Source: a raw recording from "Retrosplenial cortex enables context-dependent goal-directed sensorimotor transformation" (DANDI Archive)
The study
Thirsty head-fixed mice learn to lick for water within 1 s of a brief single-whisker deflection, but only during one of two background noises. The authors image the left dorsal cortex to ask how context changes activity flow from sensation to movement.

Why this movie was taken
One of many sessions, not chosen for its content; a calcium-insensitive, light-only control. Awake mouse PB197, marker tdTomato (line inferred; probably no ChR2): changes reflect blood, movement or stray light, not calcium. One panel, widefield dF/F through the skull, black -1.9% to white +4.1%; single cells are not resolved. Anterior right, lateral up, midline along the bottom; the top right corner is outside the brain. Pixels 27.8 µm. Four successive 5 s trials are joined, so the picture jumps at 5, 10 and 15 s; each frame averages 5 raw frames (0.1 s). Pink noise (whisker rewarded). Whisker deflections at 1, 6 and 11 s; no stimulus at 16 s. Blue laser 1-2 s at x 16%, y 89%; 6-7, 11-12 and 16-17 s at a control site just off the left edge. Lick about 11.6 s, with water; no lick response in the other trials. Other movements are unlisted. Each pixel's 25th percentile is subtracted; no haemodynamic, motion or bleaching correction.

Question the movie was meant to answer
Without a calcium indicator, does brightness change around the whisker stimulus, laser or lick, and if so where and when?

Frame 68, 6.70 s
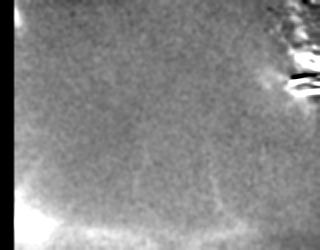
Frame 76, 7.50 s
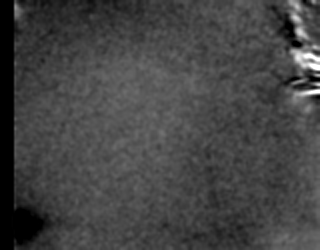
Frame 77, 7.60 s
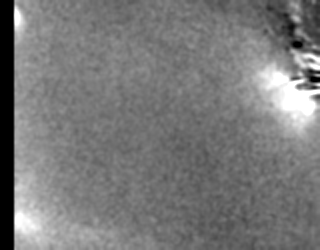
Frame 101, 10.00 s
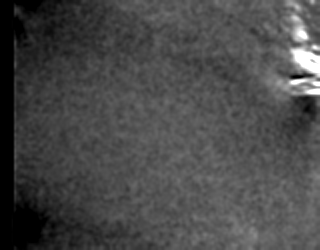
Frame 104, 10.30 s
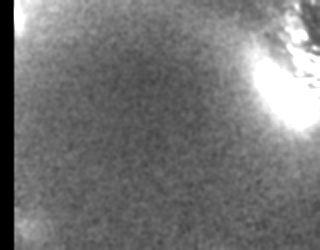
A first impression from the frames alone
A dark patch of tissue forms between two veins while those veins become bright. Seen: at 7.9-9.0 s the tissue between the two veins is darker than the surrounding cortex, while the veins and midline sinus stand out bright to 9.6 s. Frontal cortex meanwhile changes from excess to deficit and back. In the fourth trial, by contrast, tissue and veins darken together. Inference: extra blood in a local medial sensorimotor territory with less blood in its draining veins could give this opposite sign, perhaps after limb or trunk movement. A local focus change is the main alternative. The notes treat the vein brightening but not the vein-bounded shape of the tissue loss.

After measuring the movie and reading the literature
Medial cortex darkens while flanking veins brighten
In one mouse with a calcium-insensitive red protein, a patch of medial cortex and a branching, artery-like line darkened while nearby veins brightened in five episodes across three recordings, three of them following a lick, most likely an ordinary local rise in blood flow; a second mouse did not clearly show it.

What could not be tested comes first. There is no two-wavelength reflectance, raw fluorescence or body video, so blood volume, oxygenation and trigger are inferred. A second control mouse does not clearly repeat the event (0 of 3 licks), though its different vessel layout and an unspecific detector make that weak evidence.

The observation is real. In trial 2 the medial patch falls 0.3-0.4% below its flanks from 7.8 s while two veins rise to about 0.4% above their neighbours. The loss is deepest between the veins but fades behind them, so it is not strictly vein-bounded. The first reader missed a dark branching line between the veins.

This combination appears in five episodes in three movies, all from one mouse. The line's position was drawn from one episode and darkens in the other four. With general brightness removed, line and posterior vein keep opposite signs in 5 of 5 episodes, though one line value is marginal. The anterior vein leaves its usual range in only 2 of 5. Three of four licks are followed by a clear response; one is weak; two episodes have no scored lick. Body movement is therefore an inferred trigger.

Opposite signs are the main evidence. Stray light, magnified by dF/F in dark vessels, or a focus change should push arteries and veins the same way. Both remain partial concerns: vein contrast follows general brightness outside episodes (r mostly 0.63-0.76), and sharpness cannot be separated from it. For that reason the vein darkening in trial 4 is weaker evidence than it first looked.

Processing is unlikely to create the event. Each main frame averages 0.1 s, the subtracted percentile is a constant per pixel, and onset is far from a splice. Division by F0 can exaggerate vessel contrast but not give opposite signs from one light change. Trial ends do cut off recovery.

The best explanation is a local rise in blood flow: tissue and a probable artery gain blood. Whether the veins lose blood or only deoxyhaemoglobin is open. Timing does not settle it: the posterior vein peaks after the line in 2 of 3 uncut episodes, and the anterior vein before it in 4 of 5.

The passages read in the source paper do not report this; they focus on the first 120 ms. Nearest is Eyre 2025, in which draining veins first lose haemoglobin before artery and tissue gain it; Zhang 2019 shows limb-cortex filling. What is left is a single-mouse example in a fluorescence control. Its effect on calcium recordings was not measured.

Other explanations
1. Stray or general light change, magnified by dF/F in dark vessels: about 25% as a main cause of vein brightening, about 4% for the dark line. For: vein contrast follows local brightness outside episodes (r 0.63-0.76 in 5 of 6 vein traces, 0.12 in the sixth). Against: it should move artery and vein the same way; posterior vein and line keep opposite residuals in 5 of 5.
2. Axial focus change or pressure, about 10%. For: vein contrast and the vein-derived sharpness regressor co-vary (r 0.79 main, 0.97 rec_16214332, 0.70 rec_16214340), and cannot be separated; the line's regressor also correlates with sharpness (0.65, 0.90, 0.44). Against: opposite signs; line and veins dissociate at 11.1-11.5 s (line +0.18%, veins bright).
3. Lateral shift, about 4%. For: shift regressors move in the episodes. Against: line persists after they are regressed out, and lasts over 1 s at a fixed place.
4. Venous emptying by dural constriction or pressure, about 25% as main vein mechanism; compatible with hyperaemia. For: the anterior vein brightens at the lick, before the line. Against: same moment has movement.
5. Direct laser dilation (PMC5290324, abstract only), about 3%. Against: laser off the left edge in main trial 2, none in rec_16214332. It may add in rec_16214340 at 11-12 s (spot x 61%, y 89%).
6. Splice or display artefact, under 1%.

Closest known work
Nearest, PMC11931294 (Eyre 2025; opened): awake mice, locomotion; draining veins near the sagittal sinus show an early fall in total haemoglobin (minimum mean -2.8%) before the rise in artery (+7.3%, peak 3.1 s) and barrel region. Same: veins opposite to artery/tissue. Differs: multi-wavelength reflectance, measured locomotion, barrel cortex, veins later rise above baseline.
PMC6893036 (Zhang 2019; opened): locomotion raises blood volume in forelimb/hindlimb cortex, with no change or slightly brighter reflectance in frontal cortex. Same: regional darkening with a different frontal sign. Differs: 530 nm reflectance; no paired vein result in passages read.
PMC12119086 (opened): GFP signals change with locomotion and vessel dilation through blood absorption. Differs: mainly two-photon, no artery/vein territory map in passages read.
PMC7556878, PMC5290324: abstracts only.
LEFT AS NEW: only the single-trial appearance of opposite artery-like and venous signs in a red-fluorescence control, in one mouse.

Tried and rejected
1. Vein, shift and sharpness template regression: collinear, so it cannot exclude focus.
2. Tree mask from inside the main episode: circular, replaced by one from rec_16214332.
3. A fixed artery-then-vein order: rejected as general.
4. Trial 4 vein darkening as proof of independence from the tree: downgraded, as veins follow general brightness.
5. Vein-bounded patch: rejected.
6. The same dark/bright ridge counter on all five controls: not specific. In the main movie it peaks in trial 4 (1,029 dark pixels, 17-18 s, the darkened veins) as well as 8-10 s (808, 942); PB198 rec_16214374 has 117-475 throughout with no clear episode. So it cannot establish absence in PB198. In high-pass maps rec_16214373 shows veins without a clear opposite-signed tree; rec_16214374 has a dark diagonal line beside a bright vein at 0-1 s, before any lick, and faint ones near 4-5 s: ambiguous.
7. Whisker stimulus as trigger: the other whisker trials of the main movie lack the pattern.

